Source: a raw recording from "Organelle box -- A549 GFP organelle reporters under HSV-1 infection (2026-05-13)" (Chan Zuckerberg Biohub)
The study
Live A549 human lung adenocarcinoma cells, each well carrying one GFP-tagged organelle marker, are left uninfected or infected with mCherry-tagged herpes simplex virus 1 at MOI 3 and imaged by spinning-disk confocal. The collection allows organelles to be compared with and without infection.

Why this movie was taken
It is one of 9 uninfected control fields (well D3) for the marker COG8; 15 infected fields come from well C3. No virus was added here. Four panels show the same field. Top left: GFP-COG8, a Golgi apparatus marker, as the archive's maximum projection, which may not span the whole cell depth. Top right: label-free phase reconstructed from brightfield, one plane. Bottom left: the channel for the virus's mCherry, one plane. Bottom right: Hoechst (DNA), one plane. There are 8 frames, 3 h apart, at 0 to 21 h after virus was added to the infected wells; cells can move, divide or detach unseen between frames. Scale 0.352 µm per pixel. Contrast is fixed, gamma 0.7; the brightest parts can saturate. Bleaching, drift and focus are uncorrected. Fields of one well may overlap and are not independent replicates. The field was not chosen for its content and may be uneventful.

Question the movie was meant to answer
Without virus, do the Golgi marker, nuclei, cell shape and cell number change over 21 h, and if so how?

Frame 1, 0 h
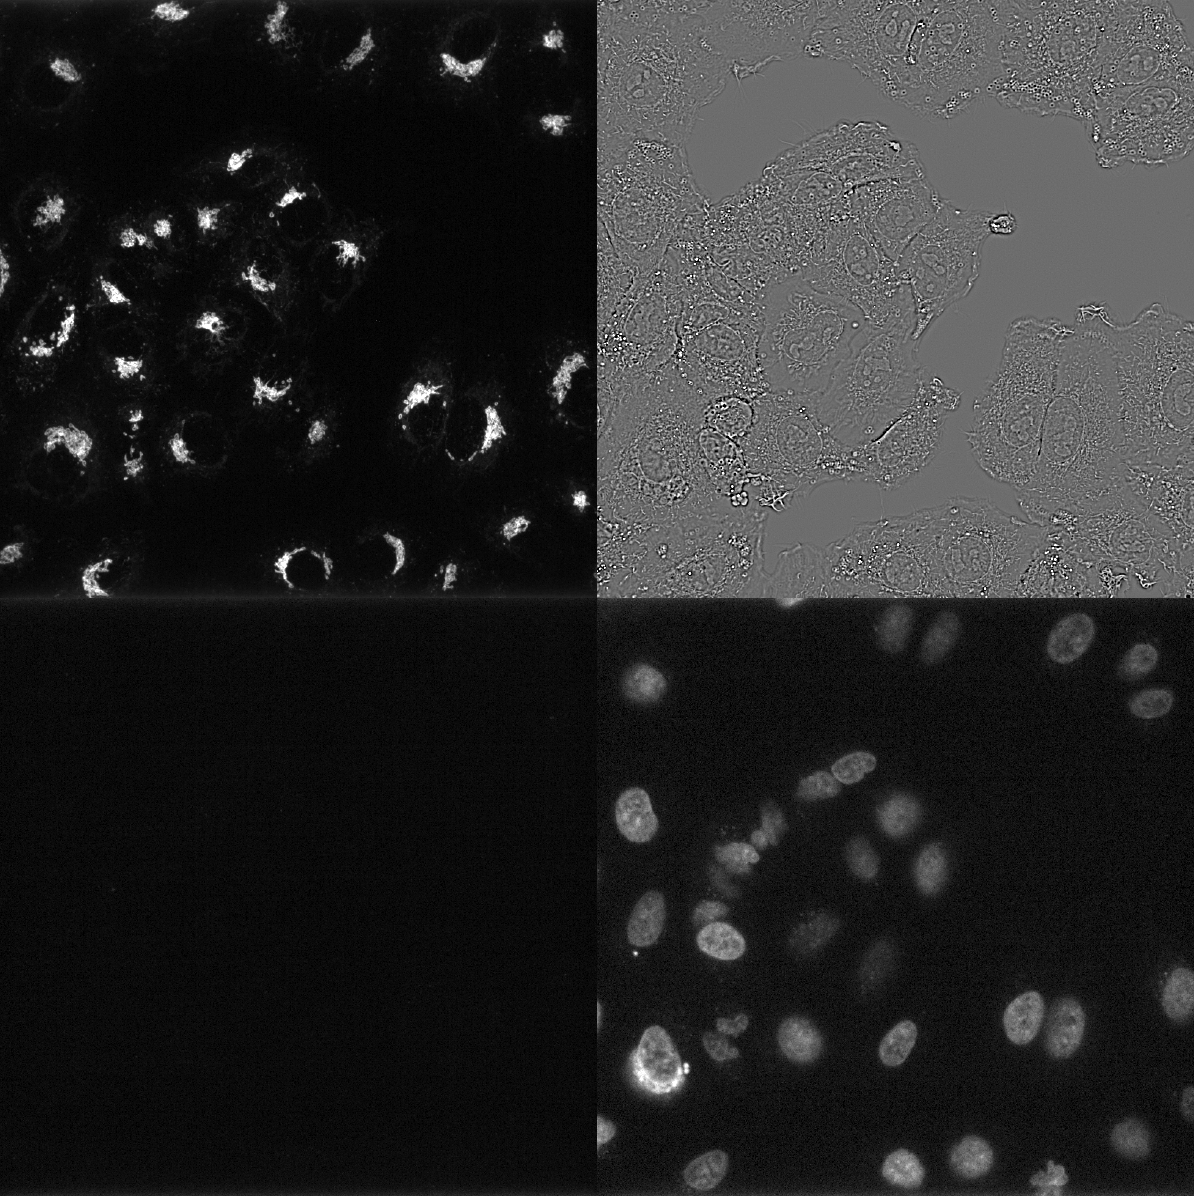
These A549 cells are spreading as flat epithelial islands with open substrate between them. With no virus added, they provide the baseline for how the Golgi, nuclei, cell shape and cell number change over 21 h. COG8 is a lobe B subunit of the conserved oligomeric Golgi complex, which tethers vesicles carrying glycosylation enzymes back to earlier cisternae. It is a peripheral protein, so its signal reports both Golgi shape and COG recruitment to membranes.

Most cells now hold a compact interphase Golgi: GFP-COG8 concentrates beside one face of the nucleus, as a tight knot or a crescent hugging the envelope, with few scattered puncta. In other mammalian cells, dynein gathers the ribbon near the centrosome along microtubules, and that probably explains this placement. The mCherry channel is essentially empty, as expected without virus.

Nuclei are mostly smooth ovals, their brightness varying partly with focus in the single plane. Toward the lower left, two small, rounded neighbours have lobed nuclei and small, separated Golgi clusters; they may be daughters of a recent division, though stressed cells could look similar. Beside them, one cell carries bright granular Hoechst signal around an intact nucleus, perhaps dye or DNA debris held in lysosomes. No cell shows clear condensed mitotic chromosomes.

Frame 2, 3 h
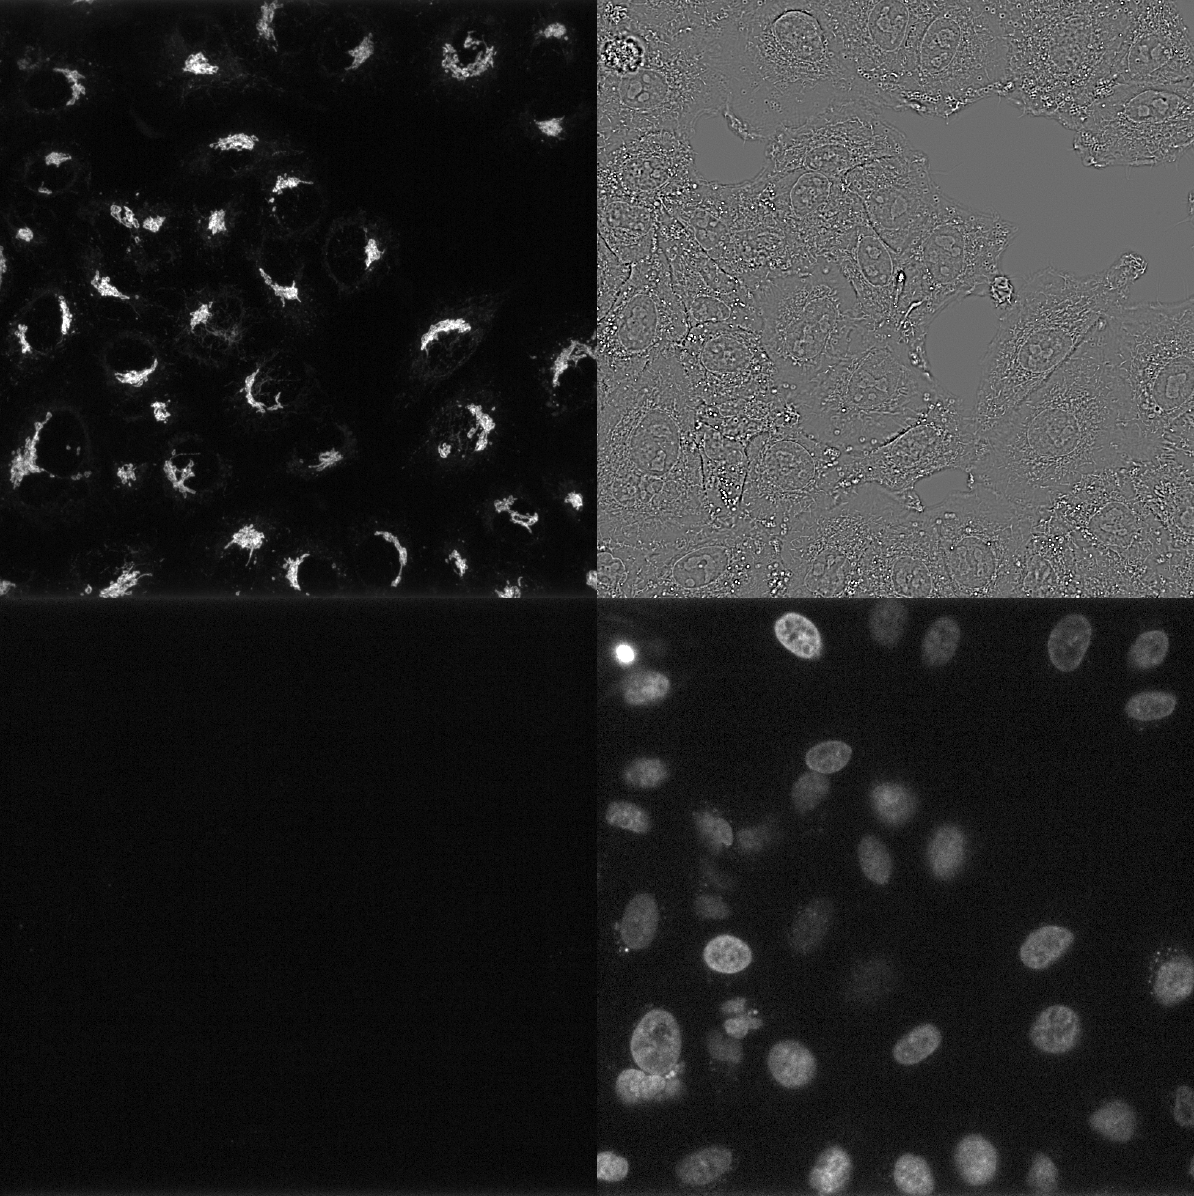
The islands are spreading and closing gaps, with bare substrate down from roughly 18% to 10% of the field, and the first cell has divided. At the left edge, one large nucleus with a COG8 mass across its face has become two nuclei of about half its area, each with its own Golgi cluster, so the whole passage through mitosis fell between frames. Of the paired cells at the right-hand gap, one nucleus has shifted about 26 µm while its neighbour stayed near its place; the moving cell has elongated along its path, probably by actin-driven crawling. Its COG8 signal still caps the nucleus. Several Golgi have opened from knots into longer crescents or partial rings with fine tubules, without general dispersal; cell flattening, nuclear rotation or cell-cycle stage could each contribute.

The two small rounded cells at lower left have flattened, each with one compact Golgi cluster. This fits daughters respreading after mitosis, though their nuclei remain lobed. The bright Hoechst halo beside them has largely gone, leaving a dimmer lobed body beneath the nucleus, whose origin is unclear.

At upper left, a small granular body with intensely compact DNA and no clear COG8 signal is probably a dead cell that died here or drifted in. The mCherry channel stays empty.

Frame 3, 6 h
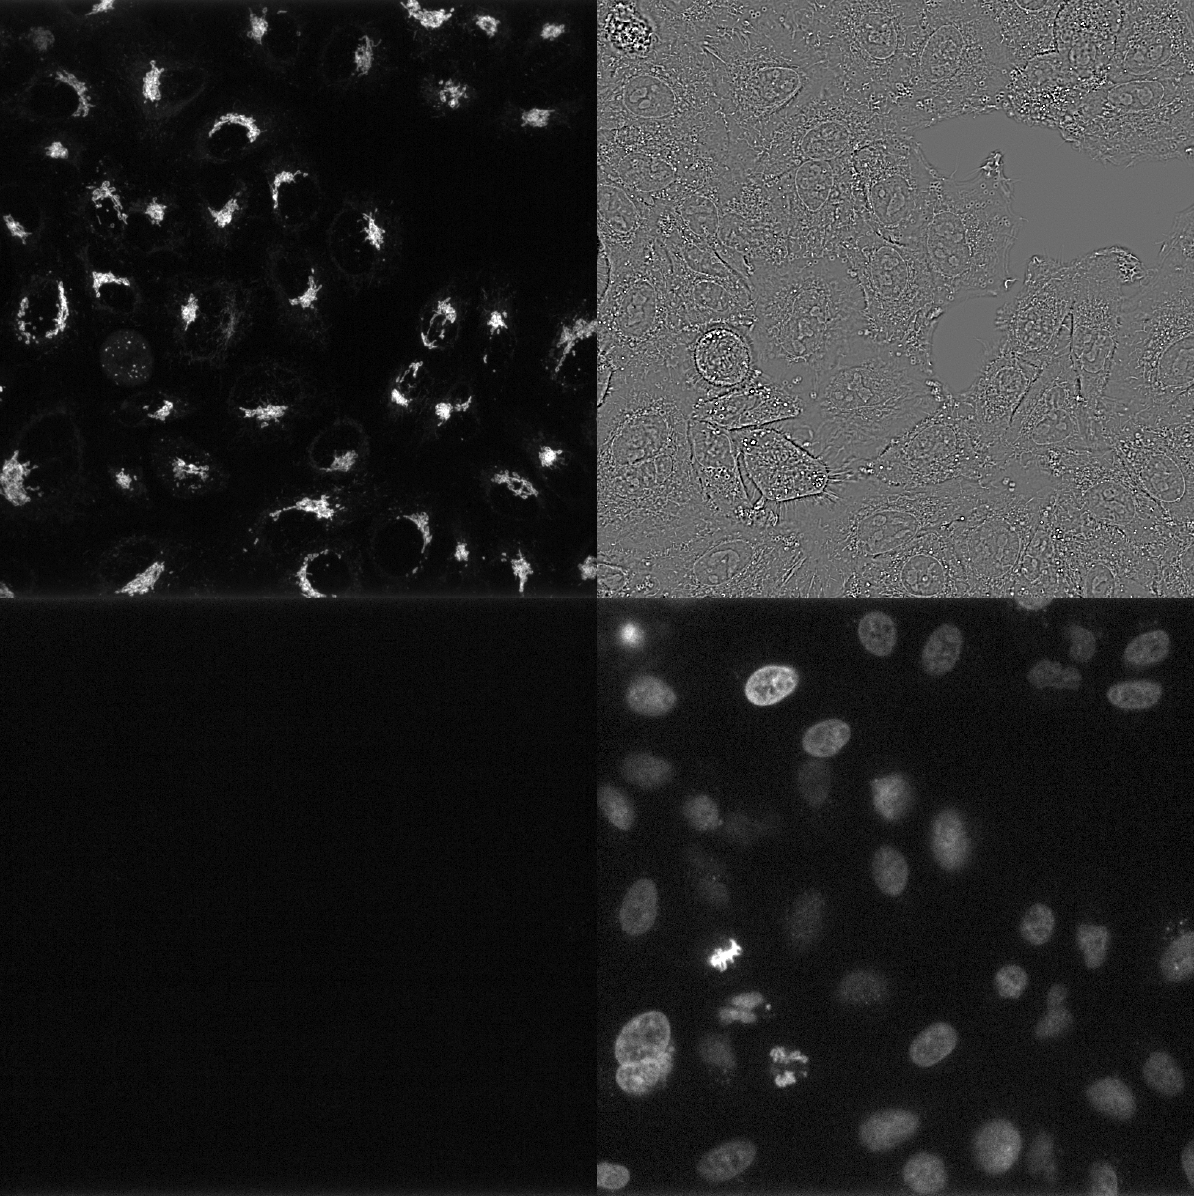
The uninfected cells are cycling, and mitosis now accounts for the largest Golgi changes. The cell left of centre that had an oval nucleus and a COG8 crescent has rounded up with condensed chromosomes, probably in prometaphase or metaphase, and its COG8 signal is now a faint haze with small puncta. In other mammalian cells, mitotic kinases such as CDK1 and PLK1 drive this ribbon disassembly, allowing Golgi membrane to be shared between daughters.

A second lower-left cell is probably in late anaphase or telophase. Its DNA lies in two bright, condensed masses about 8 µm apart, and clustered COG8 already sits between them with scattered puncta around. If so, ribbon rebuilding starts before the chromatin has decondensed; unlike the rounded cell, this one is flat and angular with spiky edges and no visible furrow, so abnormal division remains possible.

Near the right-hand gap, two nuclei have become four smaller ones, and at upper right one nucleus has become two. Each probable daughter already has a clustered Golgi, so division and reassembly fit within 3 h. Several daughters have lobed nuclei, supporting the earlier post-mitotic reading.

At the lower-left edge, the lobed body beside the large nucleus now shows nuclear texture and an outline of its own, so it is probably a second nucleus. Two smaller gaps have closed through spreading, while mCherry stays empty.

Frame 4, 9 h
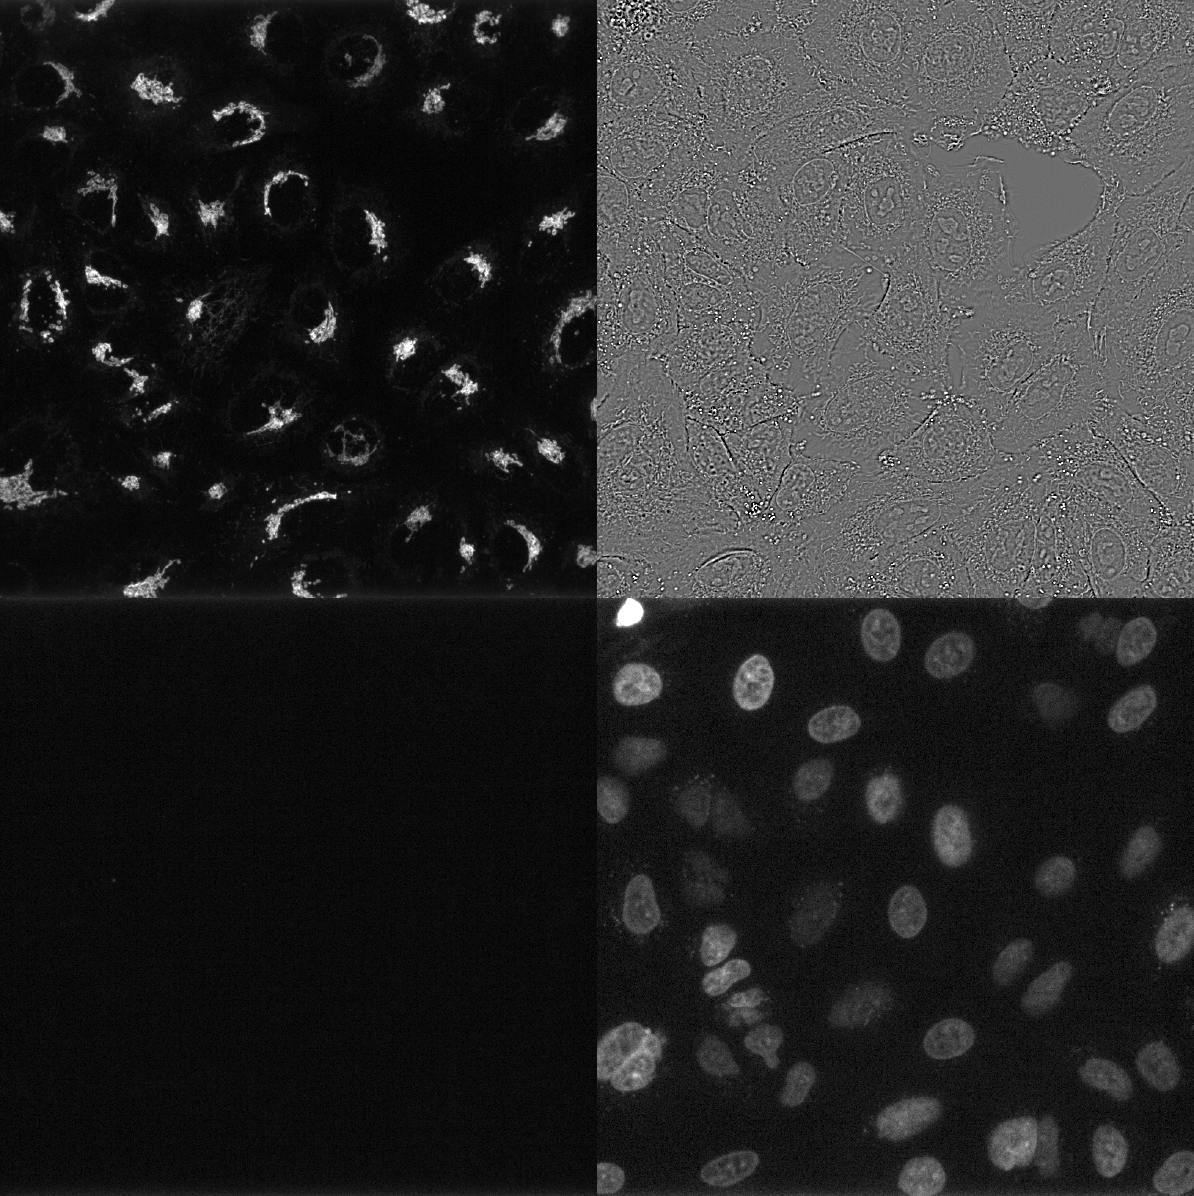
The dividing cells have completed mitosis and their Golgi has reassembled. Where the rounded cell held condensed chromosomes and COG8 haze, two small nuclei now lie close together, each with clustered COG8, and both cells have flattened. COG is probably returning to membranes as mitotic kinase activity falls and stacks rebuild. The spiky-edged cell with two condensed DNA masses has likewise given two small nuclei, one lobed, with a compact Golgi each, so it did exit mitosis.

The four daughters at the right-hand gap have separated and spread, their nuclei becoming smoother ovals. Together with neighbours, they closed the smaller gap and shrank the larger one, so division and spreading both fill the substrate, and only about 2% of the field remains bare.

Two cells now carry COG8 lace. A lower-centre cell opened its crescent into a dim network over an interphase-looking nucleus, and a large-nucleus cell left of centre keeps a bright knot but spreads a fine net across its nucleus. Stretching or G2 unlinking are possible. The dead cell's DNA is brighter and compact, consistent with pyknosis, though focus may contribute. mCherry remains essentially empty.

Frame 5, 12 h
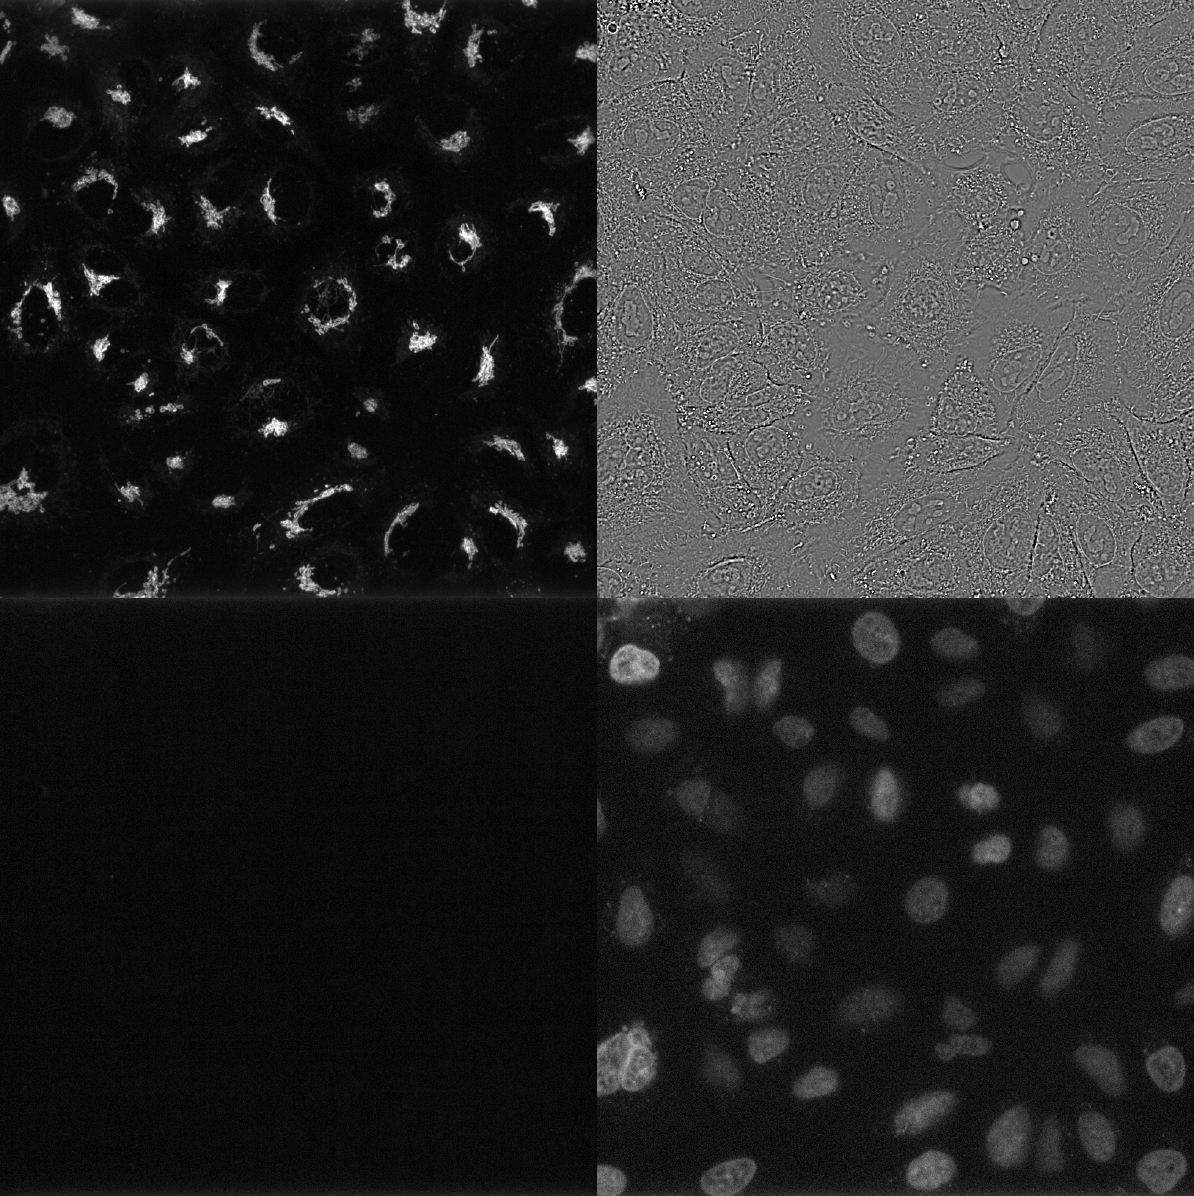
The uninfected cells have divided in a burst: five nuclei in the upper and central field have each become two smaller ones, and the lower-centre cell has divided too. Each probable daughter already has perinuclear COG8, so ribbon breakdown, sharing and reassembly again fit within 3 h, with mitosis itself unseen. Some new nuclei are lobed or indented, as in earlier daughters.

Both cells that carried lacy COG8 at 9 h are among those that divided, which favours G2 remodelling over stretching, although two cells cannot prove it. In live RPE1 cells, Golgi ribbons are compact in G1 and extend along the nuclear envelope until they largely encircle the nucleus in G2 (PMC7290758). A central cell's crescent has now opened into such a ring, with fine tubules over a single nucleus, possibly also before mitosis. But one of the new daughters, left of centre, already has an arc and threads of COG8 over its nucleus beside a knot, so an open Golgi is not confined to G2.

Two granular daughters beside the right-hand gap have pushed into it with curled Golgi, leaving only a sliver of bare substrate; division and spreading have nearly made the sheet confluent. The pyknotic body had been shifting toward the upper edge by about 7 µm per interval, and its DNA is now out of view, so it left the field; its clearance was not seen. mCherry stays empty.

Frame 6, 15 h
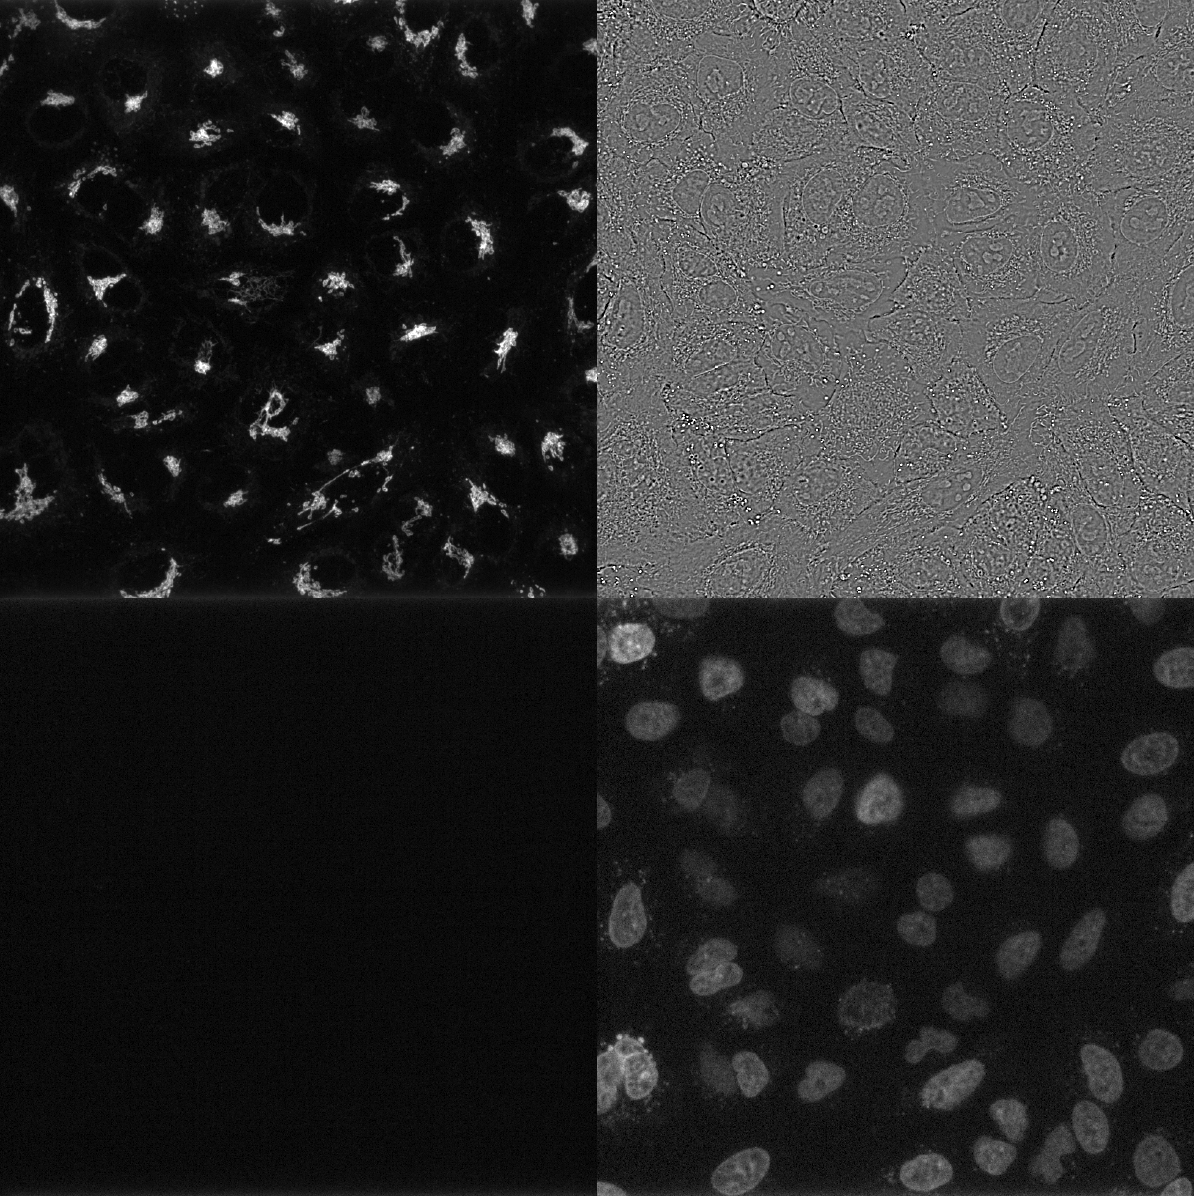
The monolayer is still proliferating, and open Golgi appear both before and after division. The central cell with the COG8 ring now has two small nuclei, each with clustered Golgi, which fits a ring in G2. To its lower left, a larger cell has drawn its Golgi into bright loops across the nucleus; its chromatin has become coarse with a ragged rim and its nucleoli have faded from the phase image, so it is probably in late G2 or prophase.

The two sisters born left of centre by 12 h show the other case. One has retracted its arc and threads mostly to a knot, while the other has spread a lace over its nucleus. As these cells were born no more than 6 h ago, their lace probably belongs to early interphase: ribbons still being rebuilt, or reversible remodelling.

Two other nuclei, near the upper and lower edges, have each become two. Both cells had perinuclear crescents at 12 h, so most ribbon disassembly, mitosis and reassembly passed unseen within 3 h. An elongated lower cell has drawn its COG8 crescent into long threads flanking its nucleus, probably along microtubules; stretching is likelier than fragmentation.

The granular daughters at the right-hand gap have flattened, with smoother nuclei, and essentially closed the sheet. mCherry stays empty.

